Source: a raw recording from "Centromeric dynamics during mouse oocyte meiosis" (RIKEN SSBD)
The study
A collection of confocal time-lapses of mouse oocytes in meiosis, on SUMO, PIAS ligases, Sgo2 and PP2A at centromeres, and on centromeric cohesion.

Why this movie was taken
It is one of several recordings of oocytes expressing mNeonGreen-PIAS(dn)-Rec8f-CENP-C, a dominant-negative PIAS tethered to kinetochores through a Rec8 fragment that, by its name, is cleavable. A parallel set uses a fragment named as non-cleavable (nc), so the two can be compared. This recording was not chosen for what it shows and may be uneventful. Left panel: fluorescence, a maximum projection of 10 planes 2.6 µm apart; green is mNeonGreen on the fusion, magenta is H2B-mCherry (chromosomes). Right panel: transmitted light, middle plane only. The field is 30 µm wide, 0.119 µm per pixel. There are 145 frames about 5.58 min apart, from 0 to 803.1 min; the stage at the first frame is not recorded. Jumps of the whole field are probably the microscope re-centring. Images are smoothed, gamma 0.8, with one fixed contrast per channel for this movie, so a weak channel can show mostly background; bleaching is uncorrected.
Question the movie was meant to answer (inferred from the record): how do the chromosomes and the tethered fusion signal behave over time in an oocyte carrying the cleavable-named construct?

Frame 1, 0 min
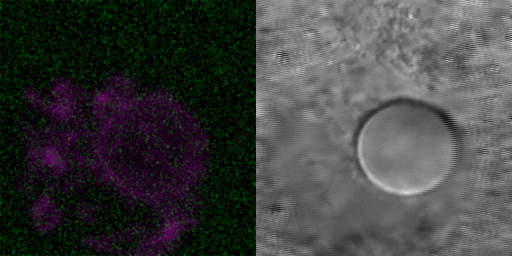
This is a mouse oocyte still in prophase I arrest, with its germinal vesicle (the large oocyte nucleus) apparently intact. The smooth nucleoplasm holds a sharply bounded nucleolus about 11 µm across, which in mouse oocytes disperses around nuclear envelope breakdown. H2B-mCherry is dim and marks decondensed chromatin, as a faint shell around the nucleolus and several diffuse clumps beside it, with no compact bivalents yet.

When mouse oocytes resume meiosis, Cdk1 activity rises, the envelope breaks down, and 20 bivalents condense and align on a spindle. Rec8 cohesin holds them together. At anaphase I, separase cleaves arm Rec8, while Sgo2-PP2A keeps centromeric Rec8 dephosphorylated and protected, so sister chromatids stay paired until meiosis II.

The experiment places dominant-negative PIAS at kinetochores, presumably to block local SUMO ligation, through CENP-C and a Rec8 fragment. If separase cuts that fragment, mNeonGreen-PIAS(dn) should leave the kinetochores while the CENP-C anchor stays, so loss of the spots would report cleavage. At present mNeonGreen forms no centromeric foci. It shows only a weak haze, slightly stronger in the cytoplasm than in the nucleus, which could be autofluorescence or a little fusion kept outside the envelope. The fusion is probably made only in small amounts so far, perhaps because its mRNA was introduced recently, although weak binding below detection is possible.

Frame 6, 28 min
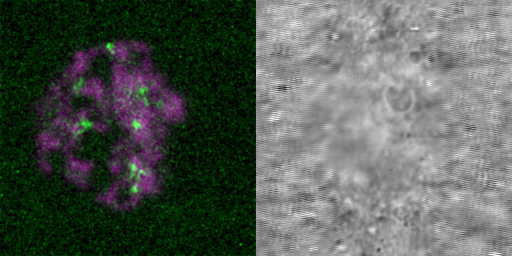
The oocyte has resumed meiosis: its germinal vesicle broke down between 17 and 22 min. At 17 min the nucleus was still smooth, with a complete nucleolus. One frame later the nucleolus was down to a partial arc, granular cytoplasm was moving into the nuclear area, and H2B-mCherry had drawn in from the nucleolar shell into brighter, irregular masses. Rising Cdk1 activity probably drives all three, by disassembling lamina and nucleolus and activating condensin. The chromosomes are still tangled clumps. The small ring at 28 min may be a nucleolar remnant or a vesicle.

mNeonGreen-PIAS(dn) foci appear clearly at 28 min, in several clusters on the chromatin, fewer than the 40 centromere pairs expected, so neighbouring centromeres probably overlap or cluster. The nuclear interior, where the haze was about a quarter weaker than in the cytoplasm at 17 min, fills at 22 min, so loss of the envelope probably lets the fusion reach centromeres. The cytoplasmic haze itself also rises by about 40% between 17 and 28 min, so the oocyte is probably still making the protein as well. Cdk1-promoted CENP-C binding could also contribute.

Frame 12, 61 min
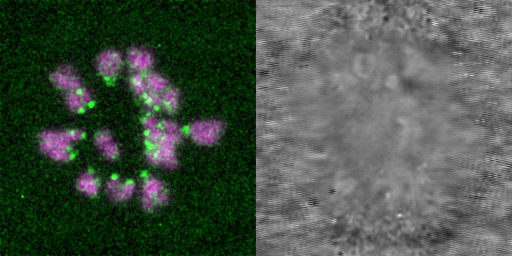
The oocyte has turned its tangled chromatin into compact bivalents and is arranging them with centromeres facing a common centre, as expected in early prometaphase I. At 33 min the chromatin still forms threads and loops. By 45 min these have shortened into dense rods, probably through condensin, and by 61 min many bodies stand apart, though fewer than 20 resolve because some overlap in projection.

The bivalents surround a chromatin-poor centre, with the brightest mNeonGreen-PIAS(dn) foci mostly on their inner edges and arms pointing outward. In other mouse oocytes, bivalents spread over a spherical spindle toward a prometaphase belt (PMC12457643). A similar mass of microtubules probably holds these bivalents, although microtubules are unlabelled. A broad granule-poor zone now surrounds them, consistent with a forming spindle excluding organelles.

The fusion also coats the chromosome arms. This diffuse signal roughly triples between 28 and 45 min, then starts to weaken by 61 min, while the foci brighten and sharpen into discrete, sometimes paired dots. mNeonGreen-PIAS(dn) has therefore loaded well beyond the kinetochores, perhaps through a DNA- or chromatin-binding part of PIAS or CENP-C, or because it is overexpressed. The foci give no sign of Rec8-fragment cleavage, as expected before separase activation.

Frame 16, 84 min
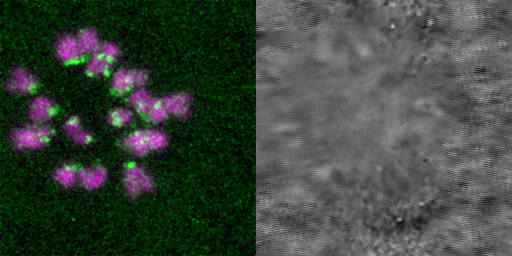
The oocyte remains in early prometaphase I and is separating its bivalents from one another while keeping their centromeres turned inward. The main change is on one side of the ring, where a crowded mass, still merged at 73 min, resolves into several distinct bodies by 78 min. Microtubule pushing and kinetochore motors, together with further condensation, probably pull them apart, though some of the gain could come from bivalents rotating in projection. The ring stays about 20 µm across, so the set has not yet gathered into a metaphase plate.

One bivalent inside the ring carries mNeonGreen-PIAS(dn) at both ends, clearest at 67, 78 and 84 min, with thinner chromatin between. Its homologous centromeres evidently point apart, which may reflect early opposing pulls. However, it barely lengthens, and stable end-on attachment in mouse oocytes usually comes hours later.

The diffuse mNeonGreen-PIAS(dn) coat on the arms falls by about 40% between 61 and 84 min, while the centromeric foci stay almost as bright. The fusion is thus becoming more restricted to centromeres as the oocyte moves further into M phase. Loss from arms with foci retained gives no sign of fragment cleavage.

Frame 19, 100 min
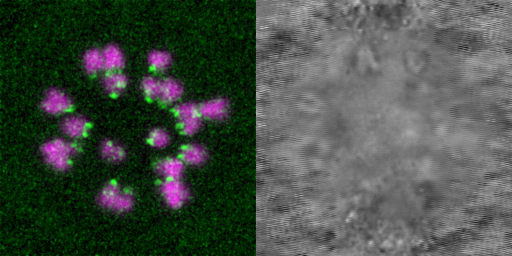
The oocyte holds its bivalents in the early prometaphase arrangement, with no net move toward a metaphase plate. The ring stays about 20 µm across and most centromeres still face inward, but neighbouring bivalents keep sliding and turning. By 89 min a merged body on the ring had resolved into two, and another bivalent had left its crowded group. Unstable kinetochore contacts and sliding along microtubules would produce such local movement without net congression.

Several bivalents, clearest at 95 and 100 min, carry two mNeonGreen-PIAS(dn) dots side by side on their inner edge, about 1 µm apart. These may be homologous centromeres both facing the centre, which would mean not yet bioriented, or resolved sisters.

The bivalent with centromeres at opposite ends rounds up and its foci draw closer and dim by 95–100 min. This weakens my suggestion of early opposing pulls, although tilting in depth could also shorten it in projection. Foci elsewhere persist, so there is no general loss that would suggest cleavage.

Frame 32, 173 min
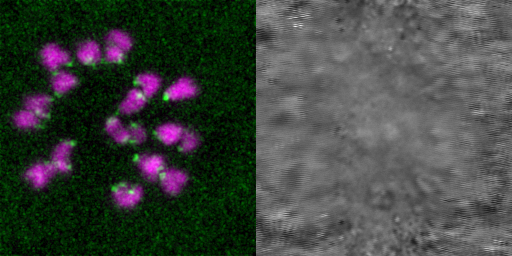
The oocyte is still in prometaphase I. Its bivalents keep a ring about 20 µm across until 162 min, with no net congression, but by 173 min one side folds inward and two inner bivalents, well apart at 162 min, come to lie together. Spindle microtubules are probably rearranging as they organize toward bipolarity, although rotation of the whole set in projection could contribute.

The inner bivalent with foci at both ends lengthens again and becomes two-lobed by 151 min, so its earlier shortening was not lasting. Another at the ring's edge has mNeonGreen-PIAS(dn) foci nearly 3 µm apart by 173 min. Such separation suggests homologous centromeres being drawn apart while chiasmata and arm cohesion hold, but tilting and transient attachment remain possible. Centromeres also no longer all face the centre.

The fusion leaves chromosomes gradually: between 100 and 173 min its arm coat falls by nearly two thirds and the centromeric foci dim by about a quarter, while H2B-mCherry holds steady. A change of depth is therefore a poor explanation, whereas turnover, or bleaching of a slowly exchanging bound pool, would fit. Because the homologues are still joined, this is poor evidence for separase cleavage.

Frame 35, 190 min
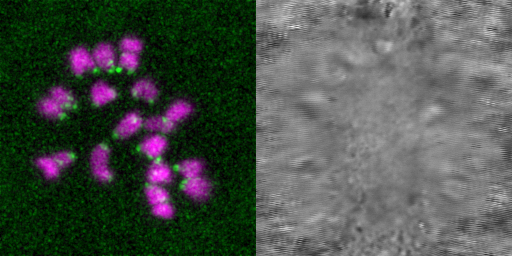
The oocyte is breaking up its prometaphase ring: bivalents move into the formerly chromatin-poor centre while the set stays about 20 µm across, so this is rearrangement rather than alignment on a plate. One ring bivalent travels several micrometres inward between 178 and 190 min, and others form an uneven row down one side. Motor-driven sliding as the spindle becomes bipolar probably causes this, although rotation of the set could add to it. The grouping of inner bivalents at 173 min does not last, which fits labile attachments.

The bivalent whose mNeonGreen-PIAS(dn) foci lay nearly 3 µm apart leaves its neighbour, straightens, and reaches almost 4 µm between foci by 184 min, holding that at 190 min. This strengthens the case for opposing pulls on homologous centromeres resisted by chiasmata, though tilt could contribute. Elsewhere, several bivalents still have both foci on one side.

The foci hold at about their 173 min brightness without recovering, so the earlier loss is not reversed. It pauses here while bivalents reposition, and cleavage remains unsupported.

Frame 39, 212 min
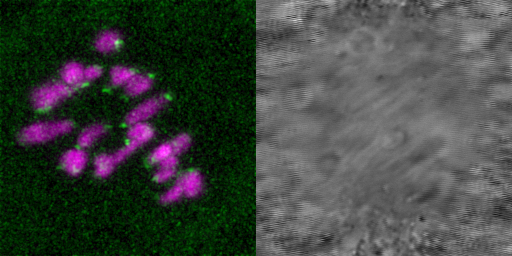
The oocyte now appears to be organizing a bipolar spindle and pulling many bivalents along a shared axis. By 201 min most bivalents have gathered into a slanted band, leaving one outlier. At 206 and 212 min several lengthen across that band, roughly parallel to one another. Faint striations in the cytoplasm run the same way, probably bundled spindle microtubules. About three hours after envelope breakdown is a plausible time for this in mouse oocytes.

One bivalent carries mNeonGreen-PIAS(dn) foci at opposite ends, about 6 µm apart, at 206 and 212 min. This shared orientation makes opposing pulls on homologous centromeres more convincing than random tilt, with chiasmata and arm cohesion resisting. Another pair of chromatin masses is linked by a thin bridge at 212 min, either a strongly stretched bivalent or two overlapping ones.

The band opens again by 212 min, so no stable plate has formed; spindle rotation may contribute. Foci persist, some fainter, without homologue separation, so this is tension rather than evidence of anaphase or fragment cleavage.

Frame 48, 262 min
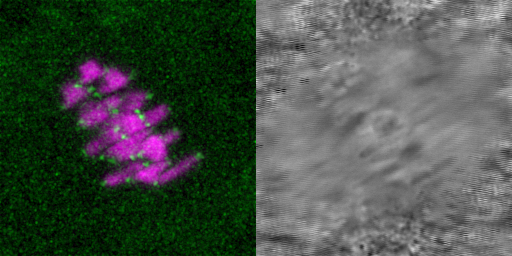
The oocyte has congressed its bivalents onto a metaphase I-like plate, about four hours after envelope breakdown. Most movement is early: bivalents close the chromatin-poor centre by 229 min, leaving two stragglers on one poleward side that join the band by 245 min. The band then persists and tightens slightly through 262 min, so the alignment that failed around 201–212 min now holds. Its staggered members still make it a loose plate.

Many bivalents lie as parallel rods across the band, aligned with the spindle-like striations, and several clear ones carry mNeonGreen-PIAS(dn) foci at or near opposite ends. Mouse centromeres sit near chromosome ends, so this fits homologous centromeres pulled toward opposite poles while arm cohesion and chiasmata resist. Kinesins pushing on arms and stabilizing kinetochore fibres probably drive alignment. Foci inside the band probably come from staggered, overlapping bivalents, though some may not be bioriented.

Foci persist and no homologue sets separate, so neither anaphase nor Rec8-fragment cleavage is evident.

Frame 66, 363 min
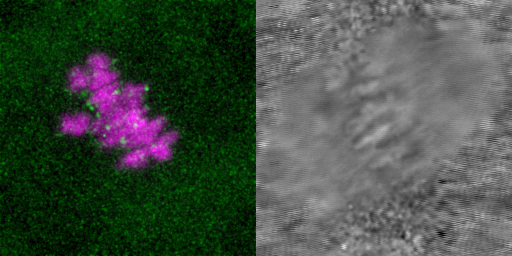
The oocyte is still in metaphase I, nearly six hours after envelope breakdown, but its plate remains dynamic. The parallel bivalents stay in one band as it tilts and shifts, and no two homologue sets move apart. At one end of the plate, two bodies drift from the main group and back. A bivalent-like body bulges poleward by 346 min and stands clear of the plate at 363 min, so the alignment I described at 262 min does not hold every bivalent. Unstable or incorrect kinetochore attachments could release it, although spindle rotation may exaggerate the gap.

Long rods, clear at 296–329 min, look shorter by 363 min, which could mean tilt, further compaction or reduced tension. Separase is probably still restrained, since homologues remain joined.

Many mNeonGreen-PIAS(dn) foci are dimmer by 363 min, though several persist. Bleaching, turnover and depth could explain this, so without homologue separation it does not establish Rec8-fragment cleavage.

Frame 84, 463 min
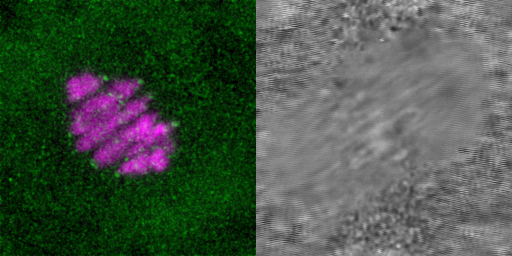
The oocyte remains in metaphase I, about 7.4 hours after envelope breakdown, and its plate stretches along the spindle axis and then tightens again. The poleward body that stood clear at 363 min has largely rejoined the plate by 368 min, and a thin rod projects from that side at 379 min. By 396 min this side has drawn in, so the outlier probably gained an attachment that pulled it back.

Bivalents become clearer parallel rods, and from about 424 min the band broadens along the axis, from roughly 9 µm deep to nearly 12 µm at 446 min. By 457–463 min it is back to about 10 µm, so the stretch is temporary and is not a steady yielding of arm cohesion. A bout of stronger kinetochore pulling or uneven bivalent oscillation could produce it, although tilting of the plate could add. Some rods span about 9 µm, although these may be two overlapping bivalents. Rods still cross the midzone, so anaphase has not begun. Compact bodies at one end of the plate shift between frames and may be poorly aligned.

mNeonGreen-PIAS(dn) foci persist, some at rod ends, but dim further, and the arm coat is no longer detectable from about 424 min, while the cytoplasmic haze brightens. Bound fusion is thus declining although soluble signal is not. Loss before homologue separation suggests turnover or reduced binding, perhaps with bleaching of the bound pool, and does not show fragment cleavage.

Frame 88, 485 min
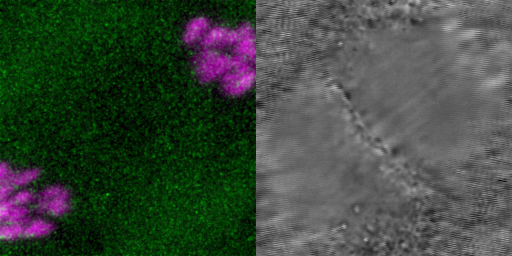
The oocyte enters anaphase I between 468 and 474 min, about 7.5 hours after envelope breakdown. Bivalents still cross the plate at 468 min; by 474 min two chromosome sets lie about 15 µm apart, then reach roughly 24 µm at 480 min and at least 29 µm at 485 min, partly leaving the field. Separase has probably cleaved arm Rec8, resolving the chiasmata, while kinetochore shortening and spindle elongation separate homologues. One body trails each set; one catches up by 480 min, the other still trails but keeps moving.

The mNeonGreen-PIAS(dn) foci were already faint: at least three quarters of their peak brightness had gone before the homologues separated. Discrete foci remain at 468 min and on one set at 474 min, then sink to about the level of noise at 480–485 min. This last step coincides with separase action and is compatible with fragment cleavage. In two nc oocytes the foci also dim at separation, losing a quarter to a half of their remaining signal, but stay clear on the chromosomes; this oocyte and two other cleavable ones lose about three quarters. The contrast favours cleavage, but few oocytes were compared, and this one had little signal left to lose.

A granular line crosses the spindle midzone from 480 min, probably central-spindle overlap or early cytokinesis.

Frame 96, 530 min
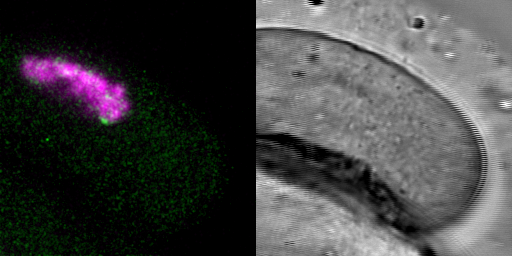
The oocyte completes anaphase I and cleaves off what is probably its first polar body, a lobe roughly 33 µm long and 15 µm wide. The field now follows this lobe's chromosome set; its sister set leaves view after 491 min. By 502 min the homologues pack into a curved plate, convex toward the outer cortex. The plate then advances on the cortex: about 14 µm separates it from the cell edge at 502 min and only about 2 µm at 530 min. Mouse oocytes normally push the anaphase spindle into the cortex by actin-driven migration (PMC6168559), which would explain this travel. Slow midzones in other oocytes furrow deep and cut off large fragments (PMC7341875), a possible cause of the large lobe here.

The midzone line is already a distinct border by 491 min, and a dark fold separates lobe from egg by 524 min, about 50 min after anaphase onset. The focal plane shifts around 513 min, so the fold may have formed before its outline became sharp. An actomyosin ring probably drives this; a remaining cytoplasmic bridge cannot be excluded.

mNeonGreen-PIAS(dn) becomes visible on the set again, both as foci along the poleward edge, where kinetochores lead, and as a diffuse coat over all the chromatin that strengthens from 491 to 513 min and then partly fades. H2B-mCherry per set does not rise over 480–513 min, so depth does not explain it, although packing and thinner overlying haze help reveal the signal. The fusion is probably rebinding chromatin as Cdk1 activity falls, so bright foci here need not be uncleaved survivors. Similar coats return in nc oocytes.

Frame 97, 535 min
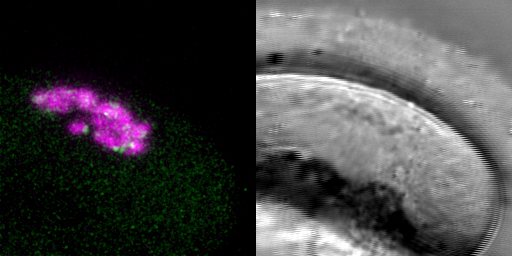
The segregated chromosome set in the probable polar body stays condensed about an hour after anaphase onset, with no sign of decondensation or a re-forming nucleus. This fits mouse oocytes, which normally pass from meiosis I to II without an interphase. The compact arc now resolves into two main masses. A chromatin body about 2 µm across lies free on the egg-facing side, with one mNeonGreen-PIAS(dn) focus at its end, as expected for a mouse chromosome with a near-terminal centromere. It could be a single dyad or a separated chromatid. A focal shift and faint haze there at 530 min suggest it was already present but blurred, so I cannot call this a new detachment.

Two or three foci also lie along the arc's egg-facing edge and near one end, where a focus was visible at 530 min. They are no longer mainly poleward, perhaps because anaphase pulling has ended and chromosomes are turning. Foci and H2B-mCherry sharpen together, so focus explains their brightening. Some fusion sits at centromeres, but because it also coats the chromatin after anaphase, these foci could be reloaded molecules as well as uncleaved ones.

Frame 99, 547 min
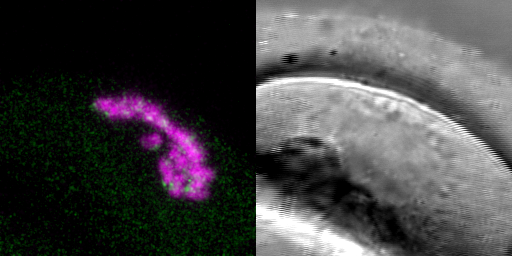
The probable polar body's chromosomes stay condensed more than an hour after anaphase onset, but the set is losing its compact shape. Between 535 and 547 min it lengthens from about 15 to 18 µm. One part draws out into a thinner band following the cortex, while the other opens into a broad lobe, with individual chromosomes still unresolved. The two masses I described at 535 min remain joined, so they are not separate groups. With anaphase pulling over, remaining microtubules and cytoplasmic flow could be rearranging the chromosomes, although a plate turning from edge-on toward face-on would look similar.

The free chromatin body stays about 2 µm across beside the arc, neither rejoining nor drifting off. Its mNeonGreen-PIAS(dn) focus is faint by 541 min, perhaps through turning or depth. Several dots persist on the lobe, especially its egg-facing side, so some fusion still remains at centromeres. The fold separating lobe from egg also persists, but completed abscission cannot be judged.

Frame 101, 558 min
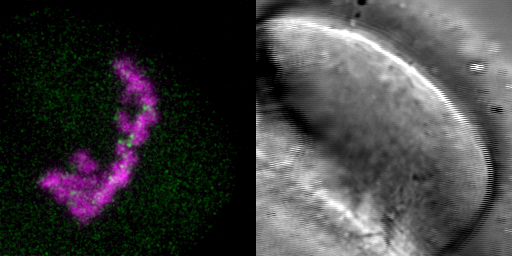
The chromosome set in the probable polar body is loosening and spreading further, with no sign of gathering on a new metaphase plate. Its broad lobe opens into a hook as the band uncurls: the path along the chromatin is roughly 25–30 µm by 558 min, against about 18 µm at 547 min. The edges become knobbly, as if single dyads are starting to protrude, yet H2B-mCherry stays dense, so the set has not decondensed. Without strong spindle tension, weak microtubule forces or cytoplasmic flow could disperse it, though rotation toward face-on probably adds to the apparent lengthening.

The free body, still beside the set at 552 min with an mNeonGreen-PIAS(dn) focus near it, can no longer be identified with confidence: chromatin knobs now touch the egg-facing side in two places, and either could be it.

Several foci remain along the arc, so some fusion still sits at centromeres. The lobe now shows a rounded outline above a straighter fold, consistent with furrow completion, but abscission is unproven.

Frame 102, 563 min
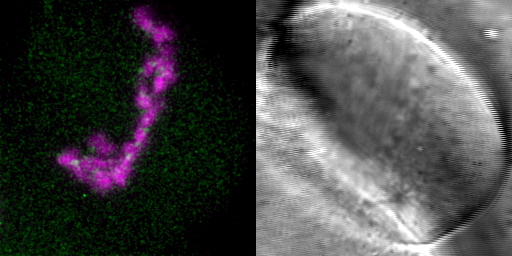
The probable polar body's chromosomes are straightening from a hook into a thinner, beaded chain. They stay condensed about 90 minutes after anaphase onset and do not gather on a plate. Their contour stays near 30 µm, but the distance between its ends grows from roughly 17 to 19 µm, so the set is mainly uncurling. The long arm narrows to about one or two chromosome widths and its beads probably include individual dyads. Residual microtubules or cytoplasmic flow could align them, although rotation in projection may contribute.

One of the two knobs noted at 558 min now merges with the arm. The other still protrudes on the egg-facing side and is the better candidate for the earlier free body, though its identity remains uncertain.

Faint mNeonGreen-PIAS(dn) foci persist along the arm and near the lower tip, so some fusion remains at centromeres. A notch is visible at each end of the lobe–egg boundary, consistent with deep furrowing, but abscission remains unproven.

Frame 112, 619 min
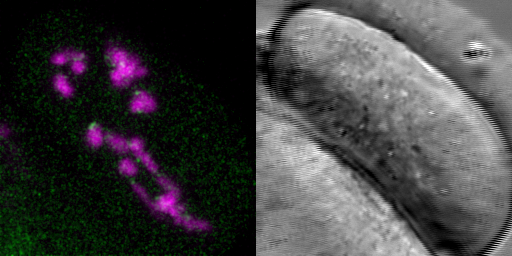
The probable polar body's chromosomes disperse into small groups and individual bodies instead of forming a metaphase II plate. The chain first breaks at 574–580 min, when its lower tip and a short rod come free. Most separation is over by 602 min, and the arrangement then changes slowly. The spindle has probably lost the ability to hold them together, leaving residual microtubules and cytoplasmic flow to spread them. About 2.4 hours after anaphase onset they remain condensed, so Cdk1 activity is probably high again.

One V-shaped group resolves at 602 min into two lobes with mNeonGreen-PIAS(dn) near their junction, as expected for sisters joined at a near-terminal centromere. Others are too crowded to judge sister cohesion. The diffuse chromatin coat falls by about 40% between 563 and 591 min and then levels off, so foci become the main mNeonGreen signal, as in prometaphase I. A focus persists at one body's end at 608–619 min, so some fusion remains at centromeres.

Condensed chromosomes appear across the boundary from 586 min and shift partly out of view by 619 min, probably belonging to the egg's set; they too show no re-formed nucleus. The boundary sharpens into a continuous dark line, making separation more likely, though still unproven.

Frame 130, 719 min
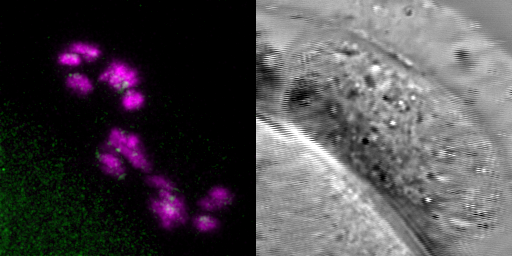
The probable polar body loses membrane integrity between 714 and 719 min, about four hours after anaphase onset. Within this single interval its soluble mNeonGreen-PIAS(dn) haze falls to background while the egg keeps its haze, so bleaching or a focus shift is a poor explanation. The faint soluble H2B-mCherry drops as well, its cytoplasm turns coarsely vesicular and its sharp outline fades, as expected if the membrane ruptures and soluble contents leak out. First polar bodies often degenerate in mice, although imaging stress could contribute. Because the egg does not drain with it, the two cytoplasms were almost certainly already separate, which finally supports completed abscission.

Earlier change was slow: vesicles became more obvious from about 653 min, and the chromosome chain split further by then, still without forming a plate. The chromosomes remain condensed after leakage, with H2B-mCherry no brighter than before; they only stand out better against the emptied cytoplasm.

Small mNeonGreen-PIAS(dn) dots remain on several chromosomes after the soluble pool disappears. This remnant is therefore bound to chromosomes, consistent with incomplete cleavage or with reloading after anaphase.

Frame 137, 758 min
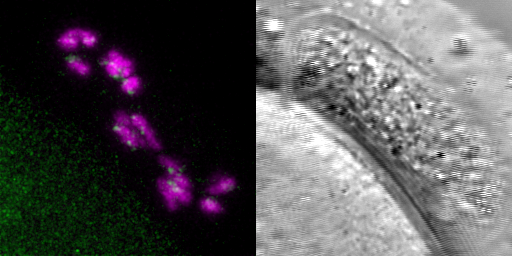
The ruptured polar body now behaves as a dead remnant: its cytoplasm keeps breaking down while its chromosomes stay almost in place. Coarse vesicles and granules spread into the smoother end by about 736 min, probably as organelles swell and fragment after leakage. The granular mass also appears to draw away from the egg, leaving a dark, streaked band about 2 µm wide, although focus could exaggerate this. The egg keeps its mNeonGreen haze and smooth cytoplasm, so the degeneration remains confined to the polar body.

The chromosome groups keep their order and spacing, apart from two neighbours in the middle group that close together by 725 min, as expected without active spindle forces. H2B-mCherry stays on condensed chromatin but declines from about 750 min, to some 15% below its level at rupture by 758 min.

mNeonGreen-PIAS(dn) foci persist, including one near the end of a small body, and do not decline with H2B-mCherry. With the soluble pool lost, reloading is now unlikely, so the remaining fusion is probably bound stably. This does not show whether it escaped cleavage or was loaded after anaphase.

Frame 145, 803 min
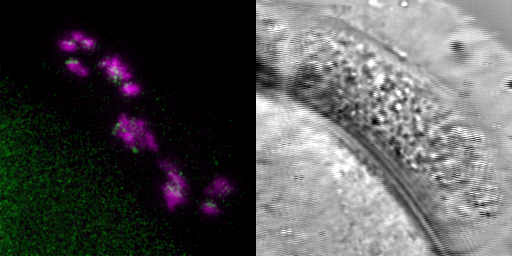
The polar body remnant stays inert: its chromosome groups hold their order and spacing to the end of the recording, and its vesicles and granules are largely unchanged. H2B-mCherry on the chromosomes falls steadily, by about a third between 758 and 803 min, and the bodies look thinner and more ragged, most clearly in the group and pair farthest along the chain. mNeonGreen-PIAS(dn) on the same chromosomes does not fall, so a shift in depth is unlikely. Slow loss of histone or DNA in the dead cell, or bleaching of mCherry that can no longer be replenished, would both fit.

The dark band between remnant and egg does not steadily widen, which weakens my suggestion of continuing withdrawal. The egg keeps its mNeonGreen haze, so it has not leaked like the polar body, although its chromosomes are out of view and arrest in metaphase II cannot be judged.

mNeonGreen-PIAS(dn) dots persist on the chromosomes, over five hours after anaphase onset, with no sign of release. Whatever cleavage occurred at homologue separation, some chromosome-bound fusion is present at the end, either uncleaved or reloaded afterwards.

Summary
This mouse oocyte completed meiosis I in view. Its germinal vesicle broke down at 17–22 min, probably as Cdk1 activity rose, and mNeonGreen-PIAS(dn) foci were clear on centromeres by 28 min. The fusion also coated chromosome arms, most strongly at about 45 min. Chromatin compacted into bivalents by 61 min, with centromeres turned inward in a prometaphase ring. The ring broke up from 173 min, and bivalents aligned on a loose plate by 262 min, their centromeres increasingly at opposite ends. Opposing kinetochore pulls, resisted by chiasmata and arm cohesion, best explain the long parallel rods; the plate stretched briefly around 446 min and tightened again by 457 min. Homologues separated at 468–474 min, as expected when separase cleaves arm Rec8. One set then approached the cortex, from about 14 µm to 2 µm away (502–530 min), and a fold cut off a large probable polar body by 524 min. Its chromosomes stayed condensed but dispersed without forming a new plate (558–619 min). It lost its soluble haze at 714–719 min, probably by membrane rupture, while the egg kept its own. Some egg chromosomes were glimpsed, condensed, at 586–619 min, but meiosis II arrest was not observed.

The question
The movie answers it partly. Chromosome behaviour through meiosis I is clear: ring (61–173 min), plate (262–463 min), homologue separation (474 min) and dispersal in the polar body (558 min onward). The fusion behaved as two pools. Its arm coat faded from about 50 min and was undetectable by 424 min. Its centromeric foci dimmed from about 100 min and had lost at least three quarters of their peak brightness before anaphase, while H2B-mCherry held steady. That long fade occurred with homologues joined, and a similar fade occurs in nc oocytes, so it is not cleavage. What remained sank to about noise at 480–485 min. This and two other cleavable oocytes lost about three quarters of their remaining focus signal at separation; two nc oocytes lost a quarter to a half and kept clear foci. This favours cleavage without proving it: each recording has its own contrast and few oocytes were compared. Fusion then returned to the chromatin at 491–513 min, so later foci do not measure what escaped cleavage. One oocyte cannot show an effect of PIAS inhibition.

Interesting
1. The probable polar body was large, about 33 by 15 µm (524 min), and its chromosomes were still about 14 µm from the cell edge half an hour after anaphase onset. Furrowing deep in the oocyte, as when the midzone moves slowly (PMC7341875), could explain it. I am confident of the size, not the cause. Whole-oocyte imaging with spindle and actin markers, against uninjected and nc oocytes, would test whether the construct contributes.

2. A free chromatin body about 2 µm across, with one focus, lay beside the segregated set at 535 min. It could be a lone dyad or a chromatid separated prematurely through weakened centromeric cohesion; confidence is low. Kinetochore counts on chromosome spreads and complete tracking would distinguish these.

3. The fusion coated chromatin just after envelope breakdown and again after anaphase, but not in late metaphase, and foci remained on polar body chromosomes after the soluble pool disappeared (719–803 min). High Cdk1 activity may weaken its chromatin binding; this is a guess, though the return of the coat is well supported. Reloading after anaphase is therefore a serious alternative to uncleaved fusion. Photobleaching the cytoplasmic pool before anaphase, or separate tags on either side of the Rec8 fragment, could tell these apart.

